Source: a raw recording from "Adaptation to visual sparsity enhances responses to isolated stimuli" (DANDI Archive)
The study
The authors image genetically targeted neurons of the motion-vision pathways in living, head-fixed Drosophila viewing light and dark patterns, and ask whether and how responses depend on stimulus sparsity, that is, whether contrast changes are rare and isolated or dense.

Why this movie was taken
It is one of many recordings across cell types (L5, Tm1, Mi1, Tm3 and others), collected to compare their responses; it was not chosen for what it shows. L5 lamina neurons (ON pathway) express GCaMP6f (brighter = more calcium) in a female 2-7 days old (w+; UAS-GC6f/R21A05AD; R31H09DBD/+). One plane, first minute (0-59.69 s) of 15 min; 195 frames, each averaging 4 raw frames, about 0.31 s apart at the stated 13 frames/s (the file also carries a conflicting rate of 3). Top: fluorescence. Bottom: difference from each pixel's median in this clip (grey none, white brighter, black dimmer). Stimulus identity and times, and scale, are not recorded. Background was subtracted and images smoothed; large alignment jumps were undone in 21 raw frames; bleaching was not corrected. Speckle is photon noise, paired black and white edges may be tissue motion, and faint stripes may be stray stimulus light. Orientation may be rotated or mirrored.

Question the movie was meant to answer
Does calcium in L5 neurons change during visual stimulation, and if so when, where and in which direction?

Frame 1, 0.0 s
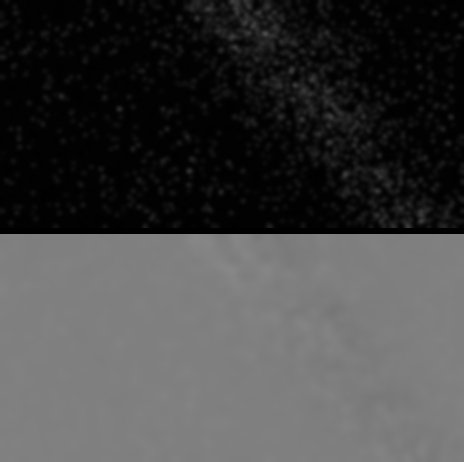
L5 neurons relay light increments into the fly's ON motion pathway, and here they sit close to their usual calcium level for this clip. Each column of the optic lobe has one L5 cell, which sends its axon from the lamina into the medulla. From other work, photoreceptors release histamine in light and hyperpolarize L1. L1 then releases less glutamate, and the loss of that inhibition, probably through glutamate-gated chloride channels, depolarizes ON cells such as Mi1 and L5. Depolarization opens voltage-gated calcium channels, so GCaMP6f would brighten when L5 is excited and dim when it is suppressed, lagging the voltage by some hundreds of milliseconds.

The dim oblique band is probably a row of L5 arbors side by side in one medulla layer, each serving a neighbouring point in visual space; single terminals cannot be resolved. The experiment asks whether contrast changes drive these arbors, together or column by column, and whether sparsity matters. For now the low GCaMP signal suggests little calcium or weak expression, and the difference view shows only faint mixed light and dark streaks along the band, as expected from noise or slight tissue shift. No coordinated response is evident.

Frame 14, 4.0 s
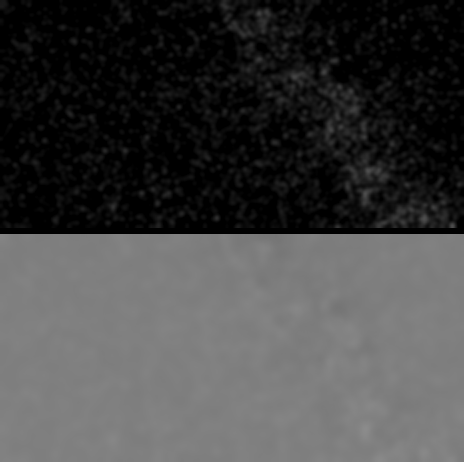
Most L5 arbors stay near their usual calcium level, and no sustained row-wide response develops. The one exception comes early: by 0.3 s the arbors at the upper end of the row have more than doubled their GCaMP signal while the rest change little, and they fade over the next second, back near baseline by 1.2 to 1.5 s. A jump within one frame followed by a gradual decay is what a brief depolarization of a few neighbouring columns would look like, since each L5 cell serves its own point in visual space. However, the patch lies at the edge of the imaged area and the row sits slightly sideways then, so brighter tissue moving briefly into the plane remains possible.

At 4.0 s, faint speckle is raised across the whole field, well away from the arbors, which probably marks stray stimulus light. The middle and lower arbors have gained several times more than their surroundings by then, so calcium may already be starting to enter them, but the gain is too small to call a response.

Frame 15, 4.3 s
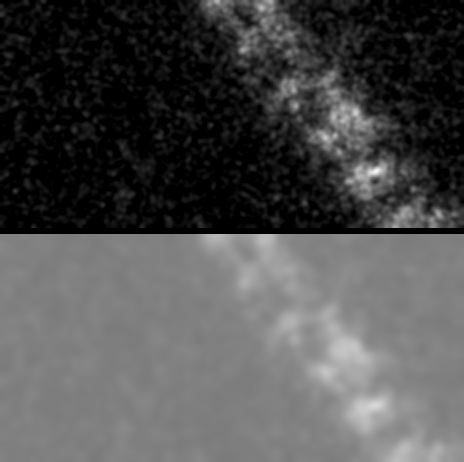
The L5 arbors now brighten together along the whole visible row, the first strong sign of a coordinated calcium rise. At 4.0 s they were barely above background; one frame later, about 0.3 s, the GCaMP signal is up roughly sixfold over rest from one end of the row to the other, fast enough for GCaMP6f reporting calcium entry through voltage-gated channels. Many neighbouring columns rising at once suggests a shared drive, probably a widespread light increment releasing L5 from inhibition, though the stimulus is unrecorded.

The rise is uneven: the lower-middle arbors are brightest, perhaps from stronger drive, more indicator or better focus. Tissue away from the row also gains speckle, probably stray stimulus light, but its mean brightness rises by only about a twentieth as much, so a glow cannot explain the arbors. The bright patches lie close to where dim ones were, without strong dark partners, which argues against sideways motion, but a shift in depth could still contribute. If calcium is the cause, the earlier dimness reflected low resting calcium more than weak expression.

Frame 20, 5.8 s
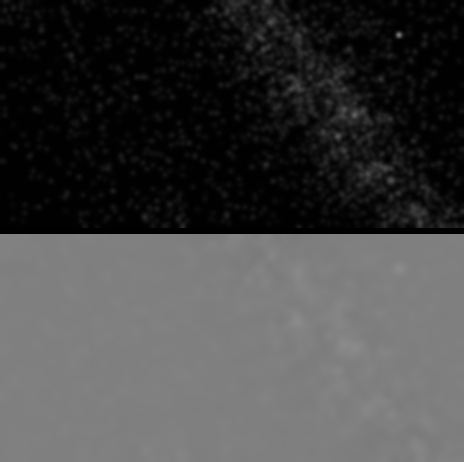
The L5 arbors hold high calcium for roughly 0.6 s and then clear it, almost back to the resting level. From 4.3 to 4.9 s the row stays bright, with small rearrangements, including earlier fading of one strand at the upper end. The GCaMP signal then drops at 5.2 s, is mostly gone by 5.5 s and is only faintly above baseline at 5.8 s, without a clear undershoot.

A rise within one frame, a short plateau and a decay of under a second fit a depolarization that ends or adapts. Calcium channels would then close, pumps and exchangers remove calcium, and GCaMP6f releases its bound calcium. Background speckle has mostly gone by 5.2 s, while the arbors still hold about half their gain. If it is stray stimulus light, the light went off at about 5 s and calcium trailed behind it, so loss of the drive is a likely reason for the fall.

The main patches in the lower half keep their places as they dim, which supports calcium over a depth shift, although small outline changes suggest some motion.

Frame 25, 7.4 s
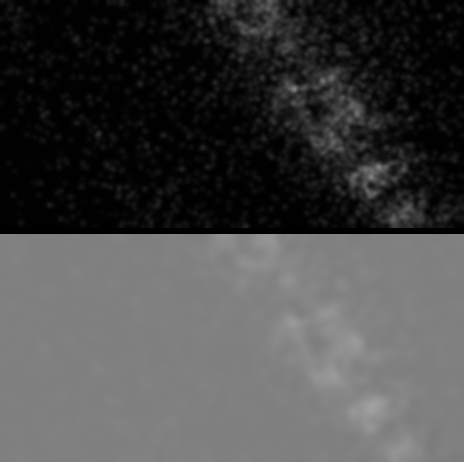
The L5 arbors take up calcium a second time along the whole visible row, which strengthens the case for real shared activity. The GCaMP signal begins to climb at 6.2 s, roughly 2 s after the first rise began, and peaks at 6.5 s. It then falls through 6.8 and 7.1 s and is only modestly above baseline at 7.4 s. A fast rise and slower fall fit calcium entry through voltage-gated channels, followed by pumping and release of calcium from the indicator.

The lower-middle arbors are again the brightest, and the main patches stay nearly in place as they fade, so a depth shift is less likely, although small shape changes suggest some movement. Speckle across the field away from the row rises as strongly as in the first response, from 6.2 to 7.1 s. It may be stray stimulus light, but a uniform glow could not produce the much larger, patchy rise in the arbors. A repeated light increment is the probable drive, and Tm3 neurons, another ON cell, recorded in a different fly also rise at about 4.3 and 6.5 s into their recording, as expected if both flies see the same light sequence.

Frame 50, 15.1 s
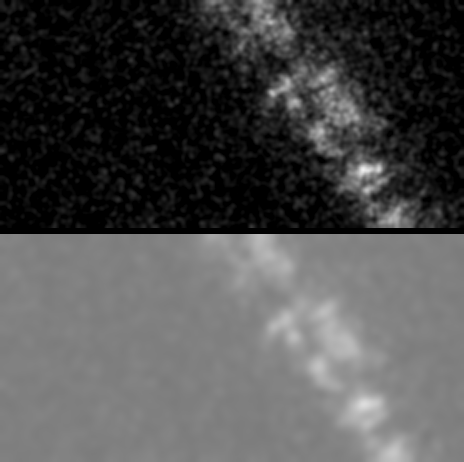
The L5 arbors take up and clear calcium four more times in this interval, peaking together along the whole row at 8.6, 10.5, 12.6 and 14.8 s. With the peaks near 4.6 and 6.5 s this makes six responses about 2 s apart, each a rise within one or two frames and a fall over about a second. Signal nearly returns to rest between them, without an undershoot, so 11.1 and 12.6 s belong to separate responses.

The same lower-middle arbor is brightest each time. It is also brighter than the row average at rest, by about half, so much of the unevenness probably reflects lasting differences in expression or focus; its lead roughly doubles during responses, so drive may differ too.

Speckle across the field rises and falls with every response. If this is stray stimulus light, L5 depolarizes during light, as expected for an ON cell. Tm3 neurons in another fly peak at nearly the same times, which points to a shared visual stimulus instead of an internal rhythm. Peaks at 14.8 s match those at the start, so adaptation between flashes is slight.

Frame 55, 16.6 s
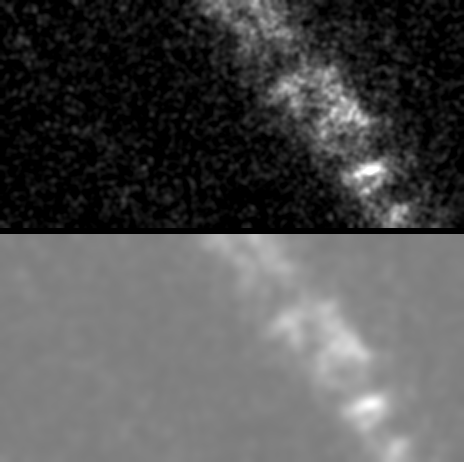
The L5 arbors clear one calcium load and take up another along the whole row, the seventh shared response. GCaMP signal is still high at 15.4 s, mostly gone by 15.7 s and near baseline at 16.0 s. At 16.3 s it is barely up, most visibly in the lower-middle arbor, and by 16.6 s every visible part of the row is bright. That arbor is again brightest, while altered fine outlines suggest slight tissue movement.

Background speckle changes first: it falls by 15.4 s while the arbors remain bright, and rises at 16.3 s while they are still dim. This lead argues against out-of-focus fluorescence. If the speckle is stray stimulus light, L5 calcium probably rises within about 0.3 s of light onset and decays after light ends, as expected for an ON cell with GCaMP6f lag. The raised speckle at 4.0 s likewise came just before the 4.3 s rise. Light would then be on for about 1 s in every 2 s, and the row follows each cycle with little change in size.

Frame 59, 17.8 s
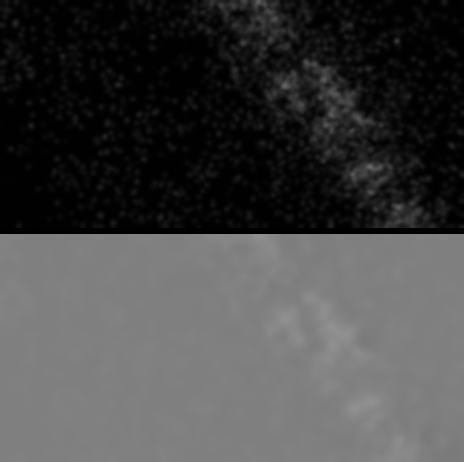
The L5 arbors hold their calcium load briefly and then clear it along the whole visible row. GCaMP signal stays high at 16.6 and 16.9 s, has begun to fall by 17.2 s, drops further at 17.5 s and is only slightly above baseline at 17.8 s, again without an undershoot. The lower-middle arbor loses the most signal and ends little brighter than its neighbours, while the main patches stay nearly in place, so calcium removal and release from the indicator explain the fall better than a depth shift.

Background speckle is still raised at 17.2 s and lower by 17.5 s. If it is stray stimulus light, L5 calcium starts to decline before the light clearly ends, hinting that the drive adapts or that inhibition builds during light. However, averaging over about 0.3 s could hide an earlier light offset. The course resembles the 4.3 to 5.8 s response, so calcium handling shows no obvious change, and the roughly 2 s cycle remains plausible.

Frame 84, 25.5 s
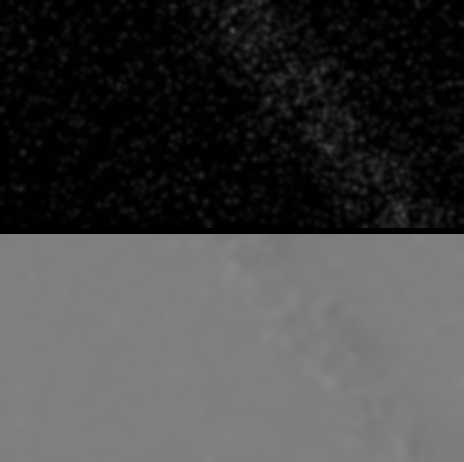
The L5 arbors finish clearing the last calcium load and then stay at rest, with no new response in any frame. GCaMP signal is back near baseline by 18.5 s and stays flat through 25.5 s, without falling below the level seen before the first rise. Faint paired light and dark edges at 25.5 s suggest a slight sideways shift rather than calcium change.

The 2 s train has therefore stopped after seven responses: continued in phase it would have lit the row about three more times before 24.5 s. Speckle away from the row also stays at its dark level, so the flashing light that probably drove L5 has ended. With nothing driving depolarization, calcium channels would stay mostly closed while pumps hold calcium low. Adaptation is a poor explanation, since the last response was as large as the first, and the quiet argues against a spontaneous steady rhythm. Tm3 neurons in another fly also give no row-wide response over these seconds, as expected if the stimulus itself paused.

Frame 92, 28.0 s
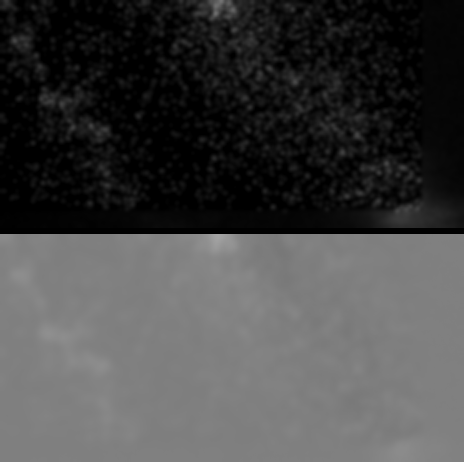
The L5 arbors in the main row show no shared calcium rise through 27.7 s; at 28.0 s a second, beaded strand beside the row lights up while the row itself is still dim except at its very top. From other work, L5 contacts L1 in medulla layers M1 and M5 (PMC7485980), so the strand is probably the arbors of L5 cells in another layer. A similar second strand stands beside the row in other L5 flies, and this one brightened weakly during the earlier flashes, so it is not merely a misaligned copy of the row.

Its rise may be the start of a new response that reaches some columns before others. Tm3 columns in a different fly also begin to brighten in turn from about 27.4 s, which favours a visual stimulus. Blank margins at the image border and a broad, blurred row show that frames were displaced here, so the first step remains uncertain.

Speckle at 25.5 to 26.5 s is only just above its dark level, far below that during the flashes, so it gives little reason to expect an L5 response then.

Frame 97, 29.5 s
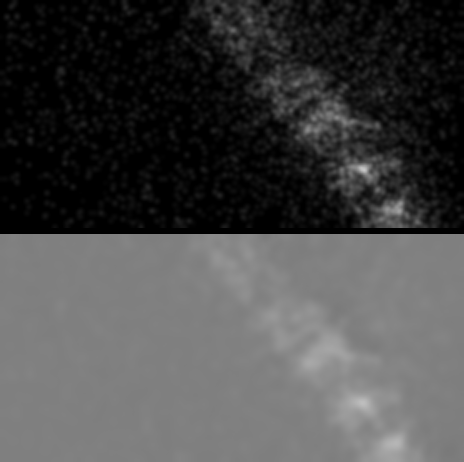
The L5 arbors pass a large calcium rise down the row, then clear it in the same order. At 28.3 s the upper arbors are already bright while the lower row is dim; by 28.6 s signal is strong along most of the row, with the lowest arbors still climbing to a peak at 28.9 s. It falls through 29.2 s to a modest level at 29.5 s, the upper arbors first. The half-rise takes about 0.45 s to travel down the row, and the row's average gain is at least one and a half times that of the earlier shared responses.

The second strand brightens in the same direction, its upper and middle beads at 28.0 s and its lower ones most at 28.3 s, so two sets of L5 arbors share the sequence. A light edge or bar crossing neighbouring columns probably opens their calcium channels in turn. Tm3 columns in another fly light up one after another at the same time, which makes tilt or settling of this brain a poor explanation, although frame displacement may distort the first step. The lower patches fade nearly in place, as expected from calcium removal and release from GCaMP6f.

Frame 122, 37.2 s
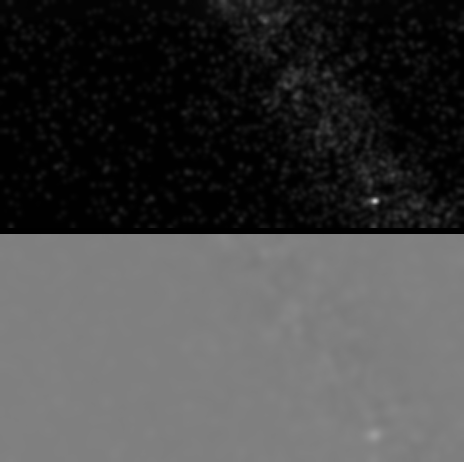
The L5 arbors finish clearing their calcium and then rest, with no further response in any frame. GCaMP signal is already near baseline at 30.8 s and stays low through 37.2 s, without an undershoot; it settles slightly above the level seen before 28 s, perhaps from a small change of focus or background light. Pumps and exchangers are probably holding calcium low while voltage-gated channels stay mostly closed.

The 2 s train has not resumed, and speckle away from the row stays near its dark level, so nothing suggests full-field flashes here. The rise near 28.6 s therefore stands alone for more than 8 s, as expected if a single edge or bar crossed these columns and left. Tm3 neurons in another fly are quiet over the same seconds. Long rests between active periods fit changing visual drive better than an internal rhythm.

The sharp point beside the lower arbors at 37.2 s is much smaller than an arbor patch and probably noise. The row has also shifted slightly by then, so faint brightening at its upper end is weak evidence of calcium entry.

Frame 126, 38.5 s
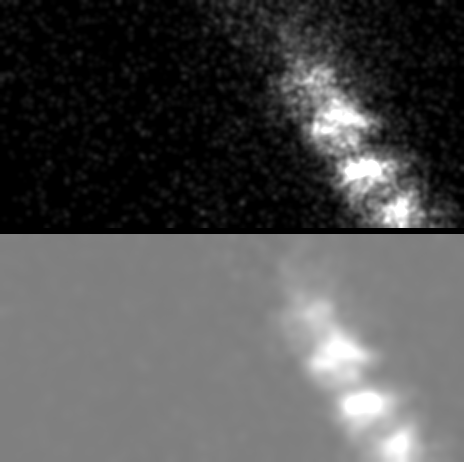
The L5 arbors load calcium again after a long rest, and this time the rise runs up the row. At 37.5 and 37.8 s they are still dim. By 38.2 s the two lowest visible arbors have brightened and the next one up has begun, while the upper row stays dim. At 38.5 s GCaMP signal is strong through the lower and middle row, fading toward the weakly lit upper end, with little gain in neighbouring tissue. That fits renewed calcium entry through voltage-gated channels, probably driven by a light increment.

The order is opposite to that near 28.6 s, when the upper arbors led, so no fixed arbor is always fastest. A stimulus edge crossing columns in the other direction is the likely cause: Tm3 columns in another fly also begin a sequence at about 38 s, running opposite to their own 28 s sequence. A blank margin at 37.5 s and a blurred row at 37.8 s show that frames were displaced just beforehand, but similar jumps appear in the Tm3 recording during its responses, so they may be alignment errors and not fly movement. Movement of this brain cannot explain an order shared by two flies.

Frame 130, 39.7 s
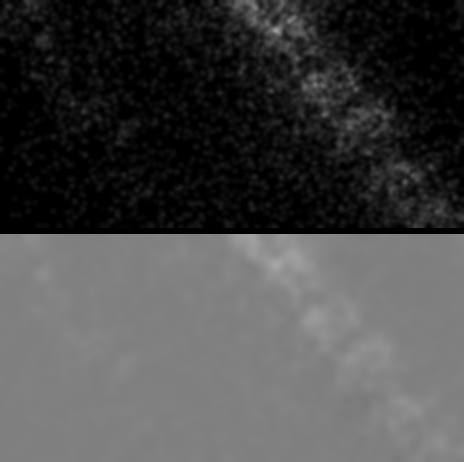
The L5 arbors finish spreading their calcium rise up the row and then clear it in the same order. The lower arbors are strongest at 38.5 s; by 38.8 s the whole row is bright, and at 39.1 s only the upper end remains strong. GCaMP signal drops everywhere by 39.4 s and is modestly raised at 39.7 s, still highest in the upper arbors. In each part of the row the signal stays above half its peak for under a second, as in earlier responses, which fits calcium channels closing while pumps remove calcium and GCaMP6f releases it.

A stimulus edge reaching the columns in turn would delay both rise and fall, as seen here. The row drifts a little sideways, but by much less than the spacing between arbors, so drift does not create the order. The faint second strand brightens late, its lower beads from 38.8 s, its middle at 39.1 s and its upper ones at 39.4 s. It is probably L5 arbors in another medulla layer carrying the same upward sequence, and its dimness when the row was brightest reflects this delay.

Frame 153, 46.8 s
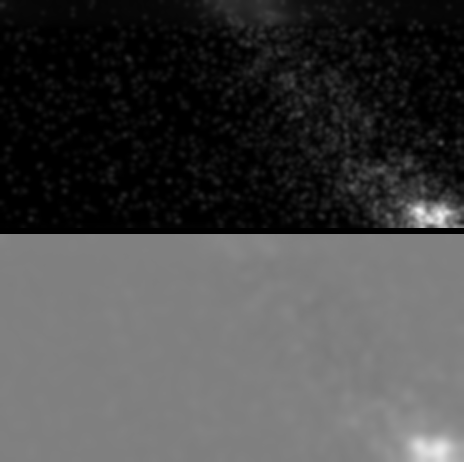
The L5 arbors return to rest for several seconds, then one end of the row becomes very bright. GCaMP signal is near baseline by 40.9 s and stays low through 46.2 s in every frame. Faint dark streaks beside the upper row are too weak, and too easily produced by drift, to show calcium falling below rest.

The lowest arbor starts to rise at 46.5 s. By 46.8 s it is intensely bright and its neighbour is modestly raised, while the rest of the row stays dim. That resembles 38.2 s, when calcium rose first at this end, so this is probably the start of another spreading response, with voltage-gated channels opening first in columns that receive the light increment first. Tm3 columns in another fly also begin to light up from one end at about 46.2 s, the same end as at 38 s, which favours a shared stimulus.

The dim margin along the upper border shows that this frame was displaced. The rise had already begun before it, so the displacement is not its cause; the bright end may itself have pulled the image alignment.

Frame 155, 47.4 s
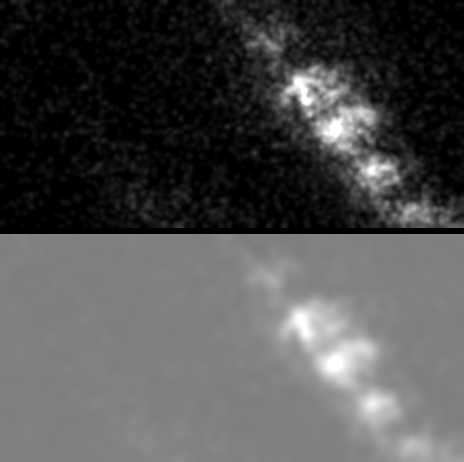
The L5 arbors pass a calcium rise up the row column by column, as expected from real calcium entry. The lowest arbor is bright at 46.8 s. By 47.1 s its neighbours are bright and the middle of the row is just rising; by 47.4 s the middle arbors are the brightest, the upper end is beginning to rise, and the lowest is fading. The lower patches hold nearly the same places from 47.1 to 47.4 s, so tilt explains the sequence poorly.

The order matches that of 38.2 to 39.1 s. Each L5 cell samples its own point in space, so a light edge or bar sweeping across neighbouring columns probably opens their calcium channels in turn. Tm3 columns in another fly pass a rise along in the same seconds. The simultaneous rises from 4.3 to 17 s came with speckle across the whole field and suggest a different stimulus, such as a wide flash. The faint haze well away from the row at 47.4 s lies along the lower part of the second strand, probably L5 arbors in another layer beginning the same upward sequence.

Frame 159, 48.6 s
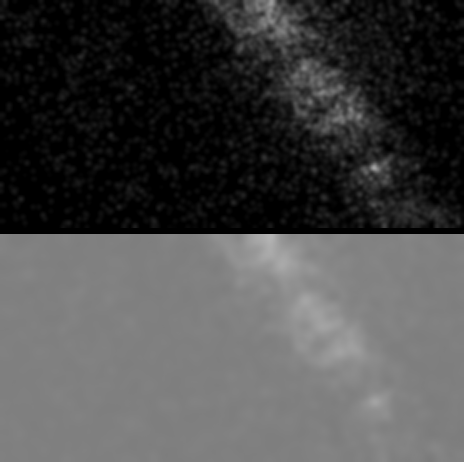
The L5 arbors complete their calcium rise up the row, then clear the load in the same order. By 47.7 s the upper end, barely lit one frame earlier, is as bright as the rest. GCaMP signal stays high along the middle and upper row at 48.0 s while the lower arbors are already fading, and at 48.3 s the upper arbors still hold most of their signal when the lowest have lost most of theirs. At 48.6 s all are modestly raised, the upper ones most, as pumps remove calcium and the indicator releases it.

The sequence is not a narrow pulse, because most of the row is active together at 47.7 s and the arbor next to the lowest brightens again then. A sweeping edge that leaves light behind it, or a wide bar, could do this, and the changed outlines mean a small change of focus could contribute.

The second strand follows the same course, its lower and middle beads bright at 47.7 s and its upper beads at 48.0 s, so L5 arbors in both layers carry the sweep. Speckle on that side of the row fades along with L5 after 48.0 s.

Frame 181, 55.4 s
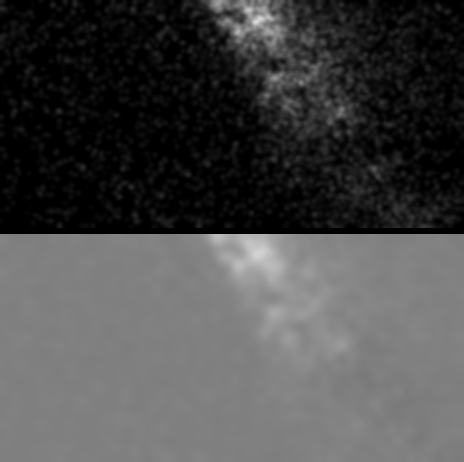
The L5 arbors finish clearing calcium, rest for several seconds, then load again mainly at the upper end of the row. GCaMP signal is near baseline at 49.8 s and stays there through 54.8 s, with no sign of suppression below rest. The uppermost arbors are only just raised at 55.1 s; at 55.4 s they are brightest, the middle ones moderately raised and the lowest two near rest.

Because the whole row was quiet just before, this is the start of a rise at the upper end, the end that also led at 28.3 s, and not the tail of one moving up. The row's outline has shifted slightly, so displacement may exaggerate the gradient.

Large responses now fall near 28.6, 38.5, 47.4 and 55.4 s, roughly 8 to 10 s apart. Sparse, repeated light edges or bars are a plausible drive. A Tm3 recording from another fly shows its large responses near 28, 39.5 and 47 s, so recurring movements of this fly are an unlikely cause.

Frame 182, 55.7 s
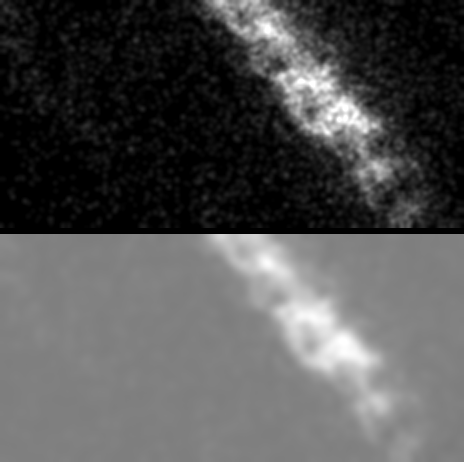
The L5 arbors now extend their calcium rise down the row. Within one frame, about 0.3 s, GCaMP signal climbs steeply in the middle arbors, which overtake the upper end. The next arbor down is moderately raised and the lowest only slightly, while the upper arbors stay bright. A single rise of uneven strength would not reverse which part is brightest, so the columns probably open their voltage-gated calcium channels at different times.

This order is opposite to those at 38 and 47 s but matches 28.6 s. A light edge sweeping either way across neighbouring columns could produce both orders, whereas fixed differences in cell speed could not. The row is also sharper and slightly displaced, so refocusing may exaggerate the sequence.

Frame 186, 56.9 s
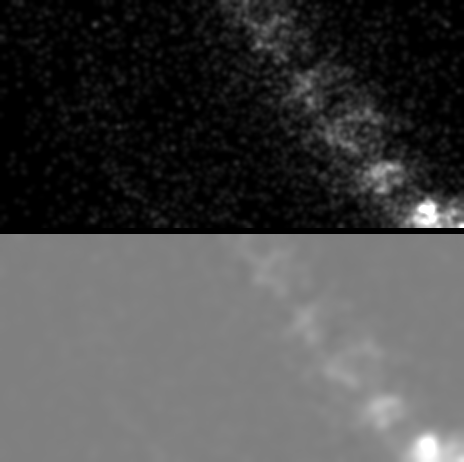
The L5 arbors finish passing their calcium rise down the row, then clear it from the upper end first. By 56.0 s GCaMP signal is high along most of the row, and the arbor that was only moderately raised one frame earlier is among the brightest. The upper and middle arbors fade through 56.3 and 56.6 s, and by 56.9 s they are only modestly raised, with the lower ones fading last. Delayed rise and fall fit a stimulus edge reaching successive columns.

The last column responds latest. The arbor at the lower end that brightens at 56.0 s stays lit to 56.6 s, while a separate arbor beyond it, at the edge of view, is still near rest at 56.3 s, rises at 56.6 s and is intensely bright by 56.9 s. It holds the same place as the arbor that led the upward response at 46.8 s, so this is probably the sweep arriving at the next column, although slight sideways drift could add to the signal.

The faint second strand follows in the same order, its middle and lower beads bright at 56.0 s and its lower ones at 56.3 s, probably L5 arbors in another medulla layer sharing the response.

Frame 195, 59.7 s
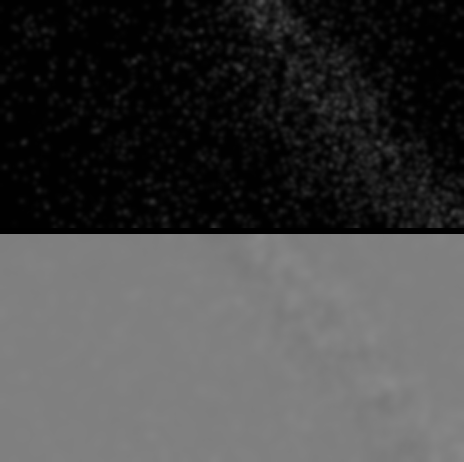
The L5 arbors finish clearing calcium and return to rest, the lowest one last. Its GCaMP signal has dropped steeply by 57.2 s, is only slightly raised at 57.8 s and is near baseline by 58.2 s. It dims almost in place from 56.9 to 57.2 s, while the arbors above keep fading and none brightens again, so this was the final column reached by the downward response. At 59.7 s the row is diffuse again, and faint paired edges at its upper end suggest slight movement rather than new calcium entry.

Over this minute, L5 calcium repeatedly rises without clear suppression below rest: seven times together along the row, about 2 s apart, then four times in sequence, down, up, up and down. Tm3 neurons in another fly show seven shared rises at the same times and four sequences, nearly aligned, with the same pattern of direction reversals. A common program of light, first wide flashes and then moving edges or bars, is therefore the likely drive, but without stimulus records its form, and any effect of sparsity, cannot be established.

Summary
L5 neurons, one per optic-lobe column, carry light increments into the medulla. From other work, light hyperpolarizes L1 and thereby releases ON cells from inhibition, in part through glutamate-gated chloride channels (PMC6845231); depolarization then opens calcium channels and GCaMP6f brightens. Here a row of L5 arbors repeatedly took up calcium and cleared it, usually within one to two seconds, by channel closure, pumping and release from the indicator.

After a quiet start (0.0 s), apart from a brief rise at the upper end, the whole row rose together seven times, about 2 s apart, peaking from 4.6 to 16.9 s. Speckle across the field, probably stray stimulus light, rose just before or with each. The row then rested from 18.5 s until about 28 s.

Four larger responses, near 28.6, 38.5, 47.4 and 55.4 s, ran along the row: down, up, up and down. A fainter second strand, probably L5 arbors in another medulla layer, brightened in the same order. By 59.7 s the arbors were back at rest.

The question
The movie answers most of it. L5 calcium clearly changes, and the direction is up: arbors are dim at 0.0 s, bright along the row at 15.1 s, still modestly raised at 29.5 s, very bright in the middle row at 47.4 s, and dim again at 59.7 s. No clear fall below rest appears, although a dim baseline could hide one. The change is confined mainly to the arbors. Tm3 neurons recorded in another fly show seven shared rises at nearly the same times and four sequences within about a second of these, with the same reversals of direction, so a common visual stimulus is the likely drive and movement of one fly is not. Frame displacements near 28, 38 and 47 s make single steps less certain. What was shown is not recorded, and sparsity cannot be assessed.

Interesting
1. Calcium rises sweep along the row in both directions, taking roughly 0.4 to 0.9 s. Edges or bars crossing neighbouring columns could do this; fixed differences in cell speed could not. Confidence is high for the order, because a second fly shows it, and moderate for the stimulus. Map each arbor's receptive field, then present edges in opposite directions.

2. The sweeping responses average at least one and a half times the size of the shared ones. Wide flashes may recruit inhibition from neighbouring columns that a narrow edge escapes, or longer rests may allow recovery from adaptation. The first flash response, after several quiet seconds, was no larger than later ones, which weighs against recovery alone. Confidence is low, since contrast may differ. Vary flash size and interval separately.

3. The row and the second strand carry the same sequence. If they are L5 arbors in different medulla layers, each cell may send one timed signal to several sets of partners. Confidence is moderate. Image single labelled L5 cells in both layers at a faster rate and compare their delays and sizes.

